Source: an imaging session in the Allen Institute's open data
# A motor cortex neuron that fired hardest after the reward was won

A mouse could earn water by activating one neuron in its motor cortex. The neuron was capable of intense activity, sustained for up to a minute. But it produced that activity at the wrong time, after the water had been drunk. Because a new trial could not begin until the cell fell quiet, these bouts stalled the task for nearly a third of the session.

The trial that followed a long bout almost always succeeded, whereas one miss was usually followed by another. Over 28 minutes the mouse's performance did not improve. The session instead shows a patch of cortex moving through slow states linked to reward and body movement, with success predicted by the state in which each trial found it.

## The circuit and the task

The cells lay 125 micrometres deep in primary motor cortex, in upper layer 2/3. Excitatory neurons in this layer combine input from sensory cortex, thalamus and one another, and drive the deeper cells that carry motor commands. In this head-fixed male mouse, nearly six months old, excitatory neurons made the calcium indicator GCaMP6s. Twenty-three cells chosen by the experimenter were imaged about 19 times a second, for 4.6 minutes of rest and then throughout the task. Activity is given as the percentage by which fluorescence exceeded a cell's quiet baseline. It is a slow, indirect measure of firing.

One cell, the conditioned neuron, controlled a motorised water spout. Each trial began with the spout withdrawing and a tone sounding. Whenever the neuron's brightness passed a threshold, the spout stepped towards the mouth, faster for a brighter signal. Nine steps, about 6 millimetres, within ten seconds made a hit, and a lick then released water. An imposed pause followed, typically six seconds after a reward and three and a half after a miss, during which the protocol called for a blue light. The apparatus then waited for the neuron to be quiet for about half a second before starting again.

The mouse hit on 44 of 85 trials, in a median of 3.7 seconds. The spout's control signal followed the neuron within 0.1 seconds, and the cell's recorded activity alone reproduces 95% of the outcomes.

In a preprint on this task, Daie and colleagues (2026) report that mice typically improve within tens of trials and that the conditioned neuron increases its activity more than its neighbours do. They also note that, as mice learn, activity lingering after reward lengthens the pauses by about a second. Here it added six seconds to the average pause from the start.

## The neuron spent its activity between trials

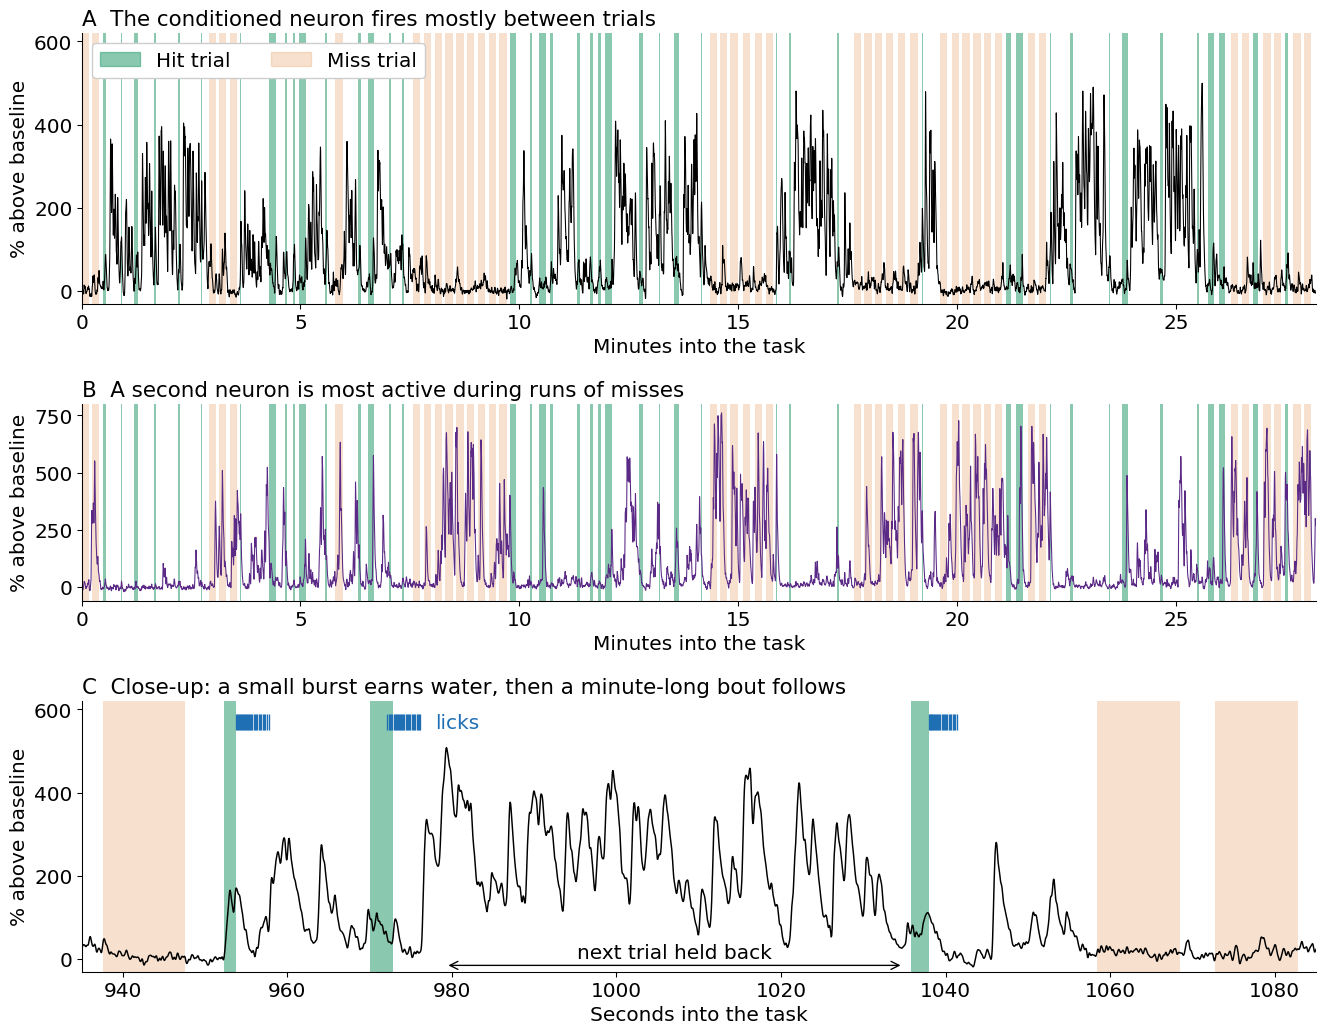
Trials occupied 36% of the session but held only 5% of the conditioned neuron's above-threshold signal. The stretches between the end of drinking and the next trial occupied 42% and held 89%. The cell averaged 23% above baseline during trials and 153% after drinking. At rest before the task it had averaged 49%.

After 24 of the 44 rewards the neuron entered a bout, meaning that it rose more than 200% above baseline. This happened after only one of the 41 misses. Bouts peaked at a median of about 420%, against about 120% for the bursts that had just earned the water. A bout was a train of surges roughly three seconds apart, which implies repeated firing rather than one slowly fading signal. Had a trial been running, this activity would typically have delivered the spout in about a second.

Instead it kept the next trial from starting. Twenty-three waits exceeded five seconds, with a median of 18 and a maximum of 55. All the waits together came to 8.4 minutes, or 30% of the session.

The rules exaggerate the contrast, because trials begin only when the cell is quiet and end soon after it becomes active. A fixed moment between trials avoids that bias. About four seconds after a reward the cell averaged 96% above baseline, and about four seconds after a miss it averaged 15%.

The tendency to fire in bouts predated the day's training. The cell produced six smaller episodes at rest, lasting 5 to 18 seconds and peaking at about 200 to 310%, and in the task a full bout followed the very first reward. Bouts were as common after early rewards (15 of 27) as after late ones (9 of 17). The cell spent 15% of the task above 200%, against 5% of the short rest. The task probably recruited a mode of activity that the circuit already had.

## Bouts began around the end of drinking

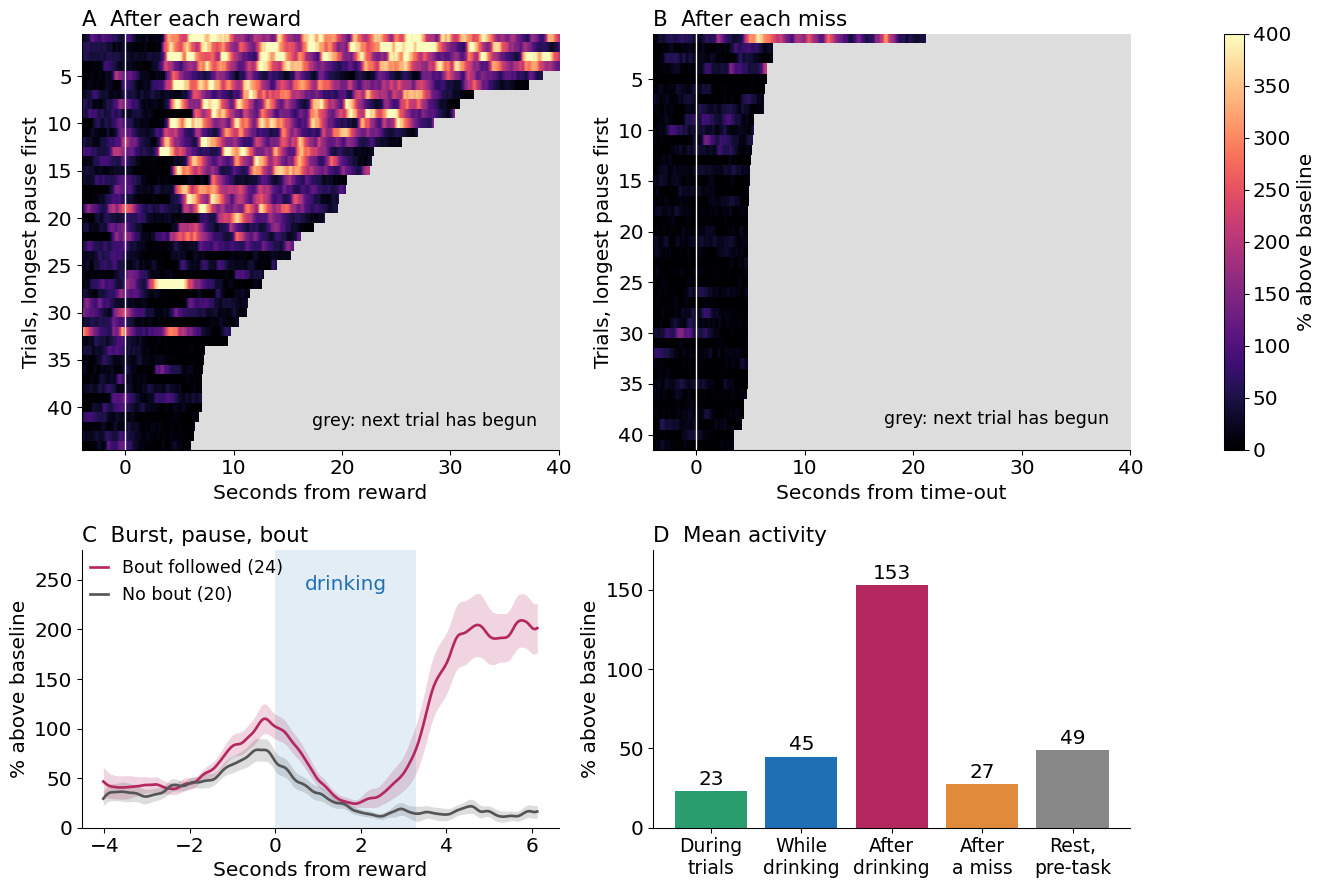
Around a reward the conditioned neuron went through three phases. It gave a small burst that moved the spout, sank towards baseline while the mouse drank, and then either stayed quiet or erupted. Drinking lasted a median of 3.3 seconds. Bouts began a median of 3.9 seconds after reward and 0.1 seconds after the last lick.

The last lick was not a precise trigger, however. A quarter of the bouts began more than 1.2 seconds after it, and later last licks did not bring later onsets. Onset was tied as closely to the reward, and so to the light command. The length of the drink mattered more for whether a bout occurred. Bouts followed 21 of 28 drinks lasting at least three seconds, but only 3 of 16 shorter ones.

During bouts the mouse appears to have been still. In 19 of the 22 long waits after rewards it never touched the spout, although the spout remained within reach. The brain, which shifts slightly when the body moves, moved about 0.4 micrometres between readings a second apart. That is close to its value at rest and less than half its value during trials.

Movement of the image cannot have produced the bouts. With the brain at the same slightly displaced position, the cell averaged about 230% during bouts and 18% during trials. Its baseline stayed within a few percent all session.

Nor did the whole field light up. The other 22 cells averaged 60% above baseline during bouts and 55% at other times. Within that nearly constant total, seven cells rose and five fell by more than chance timing would give. Most of those that fell were just as quiet after rewards with no bout, so nothing shows that the bouts suppressed them. Those that rose formed a loose group with the conditioned neuron, whose correlation with its closest partner was only about 0.4.

One possible mechanism is that this group is held down in the first seconds after reward and then released, after which mutual excitation or a steady outside input keeps it going. Reward could prepare that release. Szadai and colleagues (2022) found that reward activates VIP interneurons across the cortex, including motor cortex, and these cells are known to inhibit other inhibitory cells. No interneurons were recorded here, so the link is a guess. The bouts might also accompany something subtle, such as a posture, swallowing or whisker contact with the spout.

## A long bout foretold the next success

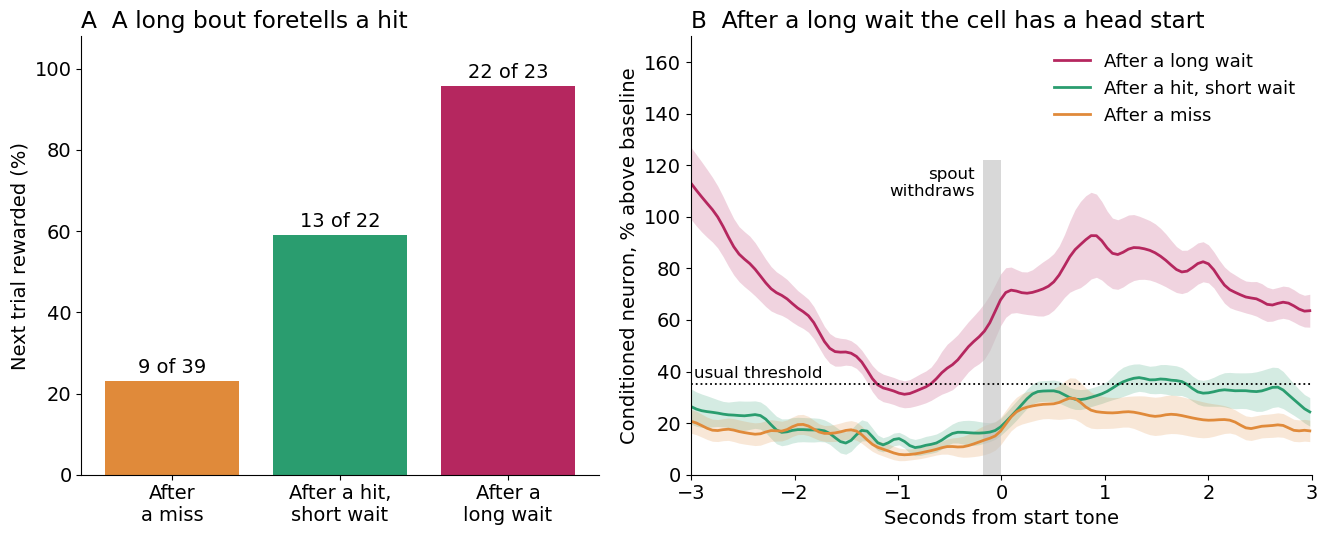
Outcomes came in runs of up to twelve hits or nine misses. A hit followed 77% of hits but only 25% of misses. The experimenter changed the threshold six times, but reshuffling outcomes within each threshold setting never produced runs this strong in 10,000 tries.

A long bout added information beyond the previous outcome. After a wait longer than five seconds, the mouse succeeded on 22 of 23 trials. After a hit with little or no wait it succeeded on 13 of 22, and after an ordinary miss on 9 of 39. Hits after long waits took a median of 2.9 seconds, against 7.8 seconds for hits that followed a hit and a short wait.

The neuron's time course suggests why. The apparatus released the next trial at the first sufficient lull, and the tone came three quarters of a second later. After a long wait the cell therefore had a head start, sitting at about 30% in the lull against 10% on other trials, with the threshold usually near 35%. It rose at the start of every kind of trial, but averaged 78% in the first second after long waits and only 25 to 29% otherwise. Leftover calcium can only decline, so the cell was probably still readier to fire. The full bout seldom resumed, however: the cell passed 200% in only 3 of these 23 trials.

The state extended to other cells. Their activity in the three seconds before the tone, without the conditioned neuron, ranked a coming hit above a coming miss 73% of the time in held-out trials. Time-shifted controls averaged about 50%. Knowing the previous outcome and wait did about as well as the cells, at 75%. Daie and colleagues likewise found that activity before a trial predicts performance, and interpreted it as preparation. In this mouse it could simply be the aftermath of the last reward.

The body offers a rival explanation. At trial onset the brain shifted by 3.7 micrometres after long waits, 2.7 after other hits and 0.3 after misses. The mouse may have been more responsive after a reward, or it may have reacted to the spout leaving its mouth. Within trials the conditioned neuron was more active when the brain was most displaced (41%) than when it lay in its resting position (10%). Its small useful bursts may therefore have a different source from its large idle ones.

The runs may be a loop, in which reward promotes a bout and the bout's tail helps earn another reward. That cannot be the whole story, because success also carried over after rewards with no long wait.

## The neuron did not learn to fire on cue

Success fell from 64% in the first half of the trials to 40% in the second. The changing threshold does not explain this. Replayed against one fixed threshold, the cell's activity would have won 32 of the first 42 trials and 18 of the last 43. With runs this long, however, halves would differ as much by chance about one time in six, so the firm result is the lack of improvement. The cell's mean activity within trials drifted down (rank correlation −0.27), while its bouts peaked about a quarter higher in the second half.

The resting neuron would have done about as well as the working one. Its activity before the task, run through the same rules, would have won an estimated 43% of trials. Given the short rest recording, the plausible range is 26 to 64%, which includes the actual 52%.

The feedback was also noisy. The threshold often sat just above the flicker in the cell's measured brightness. On miss trials, 68% of spout steps occurred while the cell's half-second average was below threshold. On hits the figure was 19%.

Two things may therefore have hindered learning. The spout often moved without a substantial burst, and the largest bursts moved nothing and postponed water. A mechanism that strengthens whatever activity precedes reward would have had little to work with. Thirst may also have declined, and the mouse's earlier training is unknown.

## Three cells nearly silent at rest tracked the spout's approach

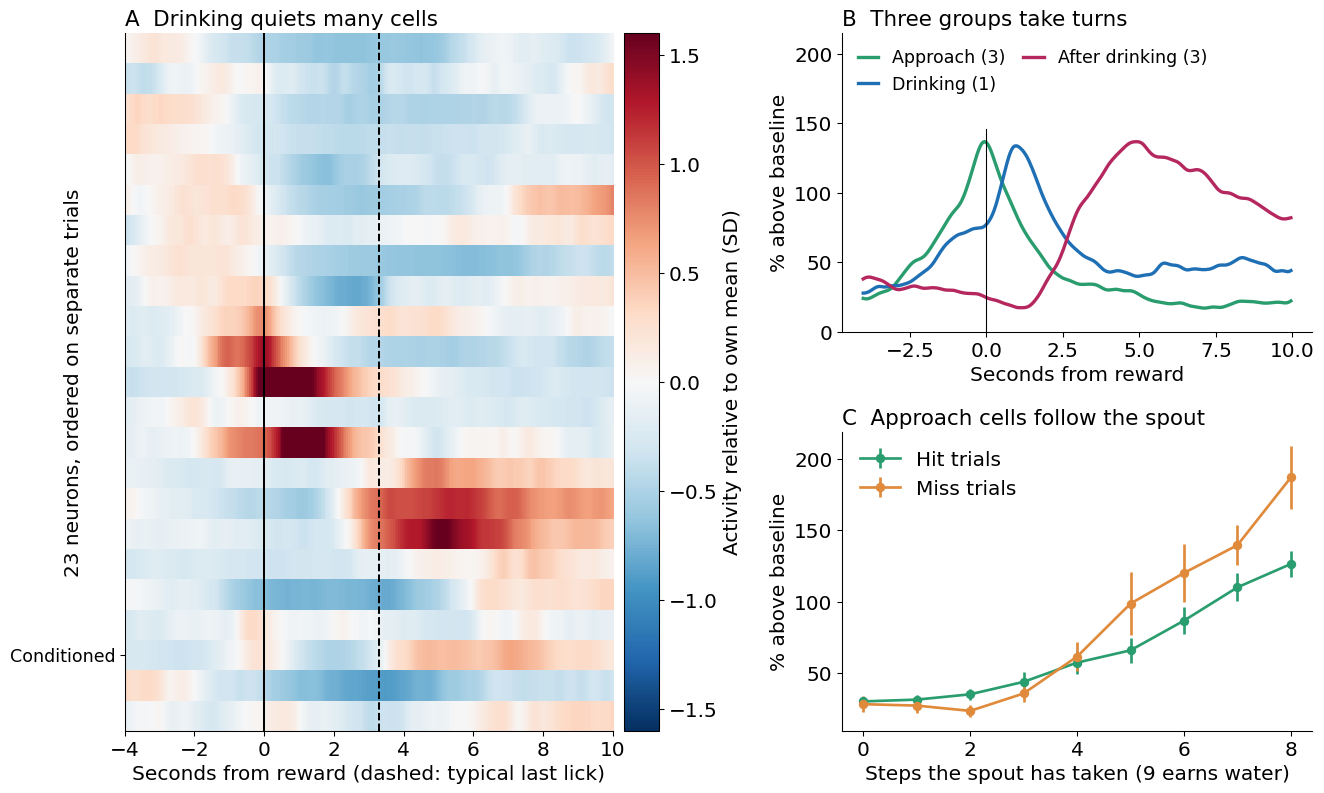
Three neurons became active just as the mouse was about to act. They exceeded 60% above baseline for at most 2% of the rest period, but for 13 to 24% of the task.

They tended to come on in order, though each responded strongly on only about 60% of hits. On average the first reached half its peak 1.3 seconds before the tongue first touched the spout, the second 0.5 seconds before, and the third at contact. The tongue was detected only on contact, so the cells need not have led the movement itself.

Their activity rose as the spout neared, whether or not water came. Together they stayed near 30% above baseline for the first few steps and climbed to 126% at the eighth step on hits. They climbed at least as high on misses that got that far. Each cell increased on nine of the ten near misses. Elapsed time was not the cause: in the last two seconds of a miss they averaged 112% if the spout had come close and 31% if it had stayed far away. Nor was nearness enough, for they averaged only 22% while the spout stayed at the mouth after drinking.

These cells probably reflect the whisker sensation of the approaching spout, or the preparation and first attempts to lick it. Either way, information about progress towards reward reached this patch of cortex.

## Drinking quieted about half the cells

While the mouse drank, 11 of the 23 neurons fell significantly below their usual level, from an average of 78% above baseline to 17%. Only two were raised. One was the last of the approach cells. The other peaked one second after water arrived and was the only neuron whose activity centred on drinking itself.

As drinking ended, three other cells took over, reaching half their peaks 2.5 to 3.6 seconds after reward. Two of them started later when the mouse licked for longer, by roughly a second for each extra second of licking, although with much scatter. Unlike the conditioned neuron, these two seem to mark the end of the action. Gaffield and colleagues (2022) described comparable cerebellar activity that ramps before licking stops.

Some apparent suppression was optical. At the start of trials that followed long waits, two of the eleven cells dimmed faster than the indicator can decay, which points to tissue movement. Yet at other times when the brain was equally displaced sideways, the eleven still averaged 73%. A stricter allowance for motion in all three directions left eight of them below their usual level. Much of the quieting is therefore probably real. It would fit local inhibition, or a withdrawal of excitation, in a part of motor cortex that is not chiefly concerned with the tongue.

Two neurons showed little or no response to the tone, the approach, drinking or its end. Both nonetheless produced signals more than 300% above baseline, and one was among the seven cells raised during bouts.

## Another neuron filled the stretches without reward

One cell behaved almost as the conditioned neuron's opposite, as the first figure shows. It averaged 24% above baseline in the ten seconds after a reward, 98% between 10 and 20 seconds, and 187% between 40 and 80 seconds. Over tens of seconds the two cells had a correlation of −0.54, beyond any of 500 time-shifted comparisons.

Nothing suggests that this cell caused the misses. Early in a trial it averaged about 230% if the previous trial had been a miss and 50% if it had been a hit. Once the previous outcome was known, it said nothing about the coming one.

It also averaged about 150% at rest. The simplest reading is that it belongs to an unrewarded state which each drink interrupts. Its activity covaried with the brain's position in depth (correlation 0.54), and allowing for motion weakened its relation to reward. That state may therefore be partly a posture.

Across all pairs of cells, the pattern of correlations in the task resembled the pattern at rest (correlation 0.47, above every one of 2,000 shuffles). The task seems to have engaged partly pre-existing groups and changed when each was active.

## What remains open

These results come from one session and 23 hand-picked cells, so the fractions are not a census of layer 2/3. Cell positions were unavailable, and signals from surrounding tissue were not removed.

Whether water itself causes the bouts is unsettled. Slow hits and near misses had similar activity during the trial, and bouts followed 5 of 12 slow hits but 1 of 10 near misses. The numbers are too small to exclude chance.

The blue light command began 2.25 seconds after reward or at time-out and lasted 1 to 13 seconds, and 17 of the 24 bouts after reward began while it was on. The cells dimmed by about 3% as it started and recovered as it stopped, so something was switched, but the records do not establish that light reached the brain, or name the virus the mouse had received. After misses the same command left the conditioned neuron essentially unchanged, and bout onset was unrelated to when it ended. An interaction between light and reward cannot be excluded.

Giving water at random times, with that command disabled, would test the central idea. If drinking alone starts a bout and improves the next trial, then the after-effects of reward on motor cortex could largely explain this mouse's runs of success.

